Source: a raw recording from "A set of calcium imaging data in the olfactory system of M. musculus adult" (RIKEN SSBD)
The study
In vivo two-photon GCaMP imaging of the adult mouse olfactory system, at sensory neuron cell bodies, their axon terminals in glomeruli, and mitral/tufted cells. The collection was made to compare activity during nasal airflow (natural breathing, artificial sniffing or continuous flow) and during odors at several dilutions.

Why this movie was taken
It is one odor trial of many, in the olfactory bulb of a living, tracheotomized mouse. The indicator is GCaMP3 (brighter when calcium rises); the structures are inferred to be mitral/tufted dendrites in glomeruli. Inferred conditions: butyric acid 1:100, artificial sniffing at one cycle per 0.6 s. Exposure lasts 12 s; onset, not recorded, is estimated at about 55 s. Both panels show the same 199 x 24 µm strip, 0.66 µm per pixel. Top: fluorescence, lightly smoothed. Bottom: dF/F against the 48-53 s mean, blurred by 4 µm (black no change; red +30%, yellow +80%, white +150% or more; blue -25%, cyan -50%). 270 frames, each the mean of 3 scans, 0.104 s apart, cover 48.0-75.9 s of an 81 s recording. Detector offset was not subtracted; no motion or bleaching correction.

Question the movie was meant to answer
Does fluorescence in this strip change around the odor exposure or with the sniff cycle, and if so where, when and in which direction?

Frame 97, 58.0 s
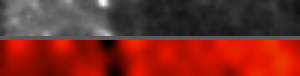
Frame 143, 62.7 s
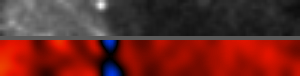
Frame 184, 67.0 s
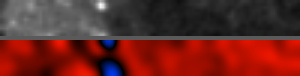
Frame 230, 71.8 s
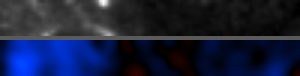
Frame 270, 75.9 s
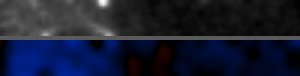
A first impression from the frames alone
Odor shifts the sniff-locked pulse in opposite directions in two neighbouring regions, reversibly. The notes measured in-phase pulses before odor. During odor the neuropil pulse comes 0.06-0.09 s earlier and the sparse-tissue pulse 0.03-0.06 s later, and both return to the old timing by 73.5-76 s. The sheets agree in outline: at 58.3, 60.7 and 65.5 s the neuropil is near its peak while the sparse tissue is low or intermediate, and at 58.0, 59.1 and 67.0 s the sparse tissue is equal or higher. One shared movement or brightness artifact cannot advance one region and delay the other. Inference: the two regions receive odor input with different latency, or local inhibition reshapes one of them. A larger calcium load or indicator nonlinearity could also move the peak time without any change in spike timing.

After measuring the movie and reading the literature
Odor moves neighbouring sniff rhythms in opposite directions
In four of four trials in one field of a mouse's smell centre, two neighbouring areas pulsed together with each sniff of clean air, but during one odor the first pulsed about 85 ms earlier and the second about 50 ms later, and both came most or all of the way back within about ten seconds after the odor.

The cause of this effect is untested: there is no recording of the sensory axons, no dilution series and no sniff trace. What is seen is clear. In four of four trials of one field, with one odor at one dilution, two neighbouring regions that pulse together in clean air come apart during odor. In the main trial the bright neuropil moves 82 ms earlier and the dim tissue beside it 52 ms later, each against its own clean-air timing; the other trials give -80 to -86 and +42 to +54 ms. The lag between them goes from about -10 to about +120 ms.

The first reader named a fair test: use rise onset instead of peak. The shift survives, in trough, 20% rise, half-rise and peak. Simulated indicator behaviour gave -26 to +3 ms; it may add to the neuropil's advance but did not produce a delay. Averaging three scans per frame does not create or distort the shifts. Movement is too small. Light leaking from the neuropil would hide the delay: removing an assumed 4-12% of it raises the delay to 60-115 ms, so its true size is uncertain.

Several measurements limit the claim. Both regions drift later during the odor, so a small shared clock change is possible; the relative shift is firmer than either absolute one. The neuropil's return is incomplete in two of four trials, its pulse nearly vanishes for a few seconds after odor, and it ends at about 40% of its old size. I first thought the neuropil jumped while the dim side drifted; the dim side is already 30-39 ms late within 1.2-3.2 s, and earlier still after leakage is removed, so I withdraw that.

The map is a step rather than a gradient, as expected for two separate signals. The dim side may be local tissue or out-of-focus light from other glomeruli.

Two explanations remain. Odor input may reach the two signals at different latencies and add to a shared airflow pulse (about 55%), or inhibition may reshape one or both (about 35%). Latencies specific to glomeruli, largely inherited from sensory axons, are documented. The nearest paper I opened shows odor-evoked phase advance in putative mitral cells (PMC7378796); the simultaneous opposite delay next door is what it lacks.

The likely source is titled "Mechanosensory-based phase coding of odor identity in the olfactory bulb" (cited). I could not open it, and it very probably covers odor-dependent sniff phase. This is a clean, repeated example of a known kind of result.

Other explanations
1. Inhibition trims the early part of the S pulse and/or odor drive overcomes baseline inhibition in N. For: phase advance of this kind is known in putative mitral cells (PMC7378796); N is suppressed after odor. Against: nothing decisive. About 35%; may act together with latency.

2. Larger calcium load or GCaMP3 kinetics. Static monotonic nonlinearity cannot move trough and peak. In a simulation, 2-3x gain or added tonic drive gave -26 to +3 ms. It was not fitted to GCaMP3, so it bounds rather than excludes: it may supply part of N's advance, and in no tested case gave +50 ms. Under 10% as main cause.

3. Sniff pump timing changed with the odor. Cannot change the relative lag of about 130 ms. In favour of a small effect: both regions drift later during odor and the best odor-period frequency is 1.661-1.663 against about 1.666 Hz. A common change of about 50 ms would make S's delay zero and N's advance larger; about 10%. So "different" is firmer than "opposite in absolute time".

4. Motion or focus. The bright spot (saturated, so a rough marker) moves 1-2 µm in the main trial and 0.4 µm or less in two replicates with the same shift. Rejected.

5. Light from N leaking into S. S keeps pulsing after odor at 2.4-3.4 times N's amplitude, so it has its own signal. Subtracting 4-12% of N raises the S delay from 42-54 to 60-115 ms: leakage hides the delay. The true size of the S delay is therefore uncertain.

6. S is out-of-focus light from other glomeruli or deeper layers. Not excluded, about 40%; brighter and dimmer S pixels shift alike. It changes which tissue is late.

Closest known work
Nearest paper opened: PMC7378796. In anesthetized mice, putative mitral cells fire earlier in the sniff during excitatory odor responses (268.6 to 206.7 ms), putative tufted cells barely change. Same: odor-evoked advance of tens of ms against the cells' own baseline. Left as new here: a simultaneous, opposite delay in an adjacent region, one field, one odor.

Iwata et al. 2017 (not open, not read): probably the same dataset; title claims phase coding of odor identity, which may leave nothing new.

PMC6597857 (opened): artificial inhalation with two-photon imaging; latencies differ between cell types, and one glomerulus differs between odorants. Differs: single inhalations.

PMC8059884 (opened): glomeruli activated by the same odorant have different glutamate latencies, largely matching sensory input.

PMC6397951 (opened): juxtaglomerular latencies are glomerulus-specific over about 150 ms; states as background that juxtaglomerular firing shifts in phase with odor.

PMC12236928 (opened) and PMC5890244 (opened): early- and late-activated glomeruli, with inhibition acting on late ones.

PMC5179112 (opened in passages): respiration gating of mitral-layer input.

PMC3610170 (opened in passages): tests diffuse signals beyond glomeruli; relevant to what S may be.

Also opened in passages, background only: PMC7485133, PMC13330860.

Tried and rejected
Peak-only artefact: rejected. Motion: rejected. Leakage from N creating the S pulse: rejected. Frame averaging: sampling a simulated pulse as three-scan means returned 0, -85 and +50 ms unchanged. Different pace of the two shifts: tested and withdrawn. Alternative clocks of 1.622 and 1.711 Hz, a one-cycle slip across the odor gap, are local minima but disagree with within-period frequencies. Fall time was too noisy to use (SD 40 ms). A check stopped on a script error and was redone as a check.

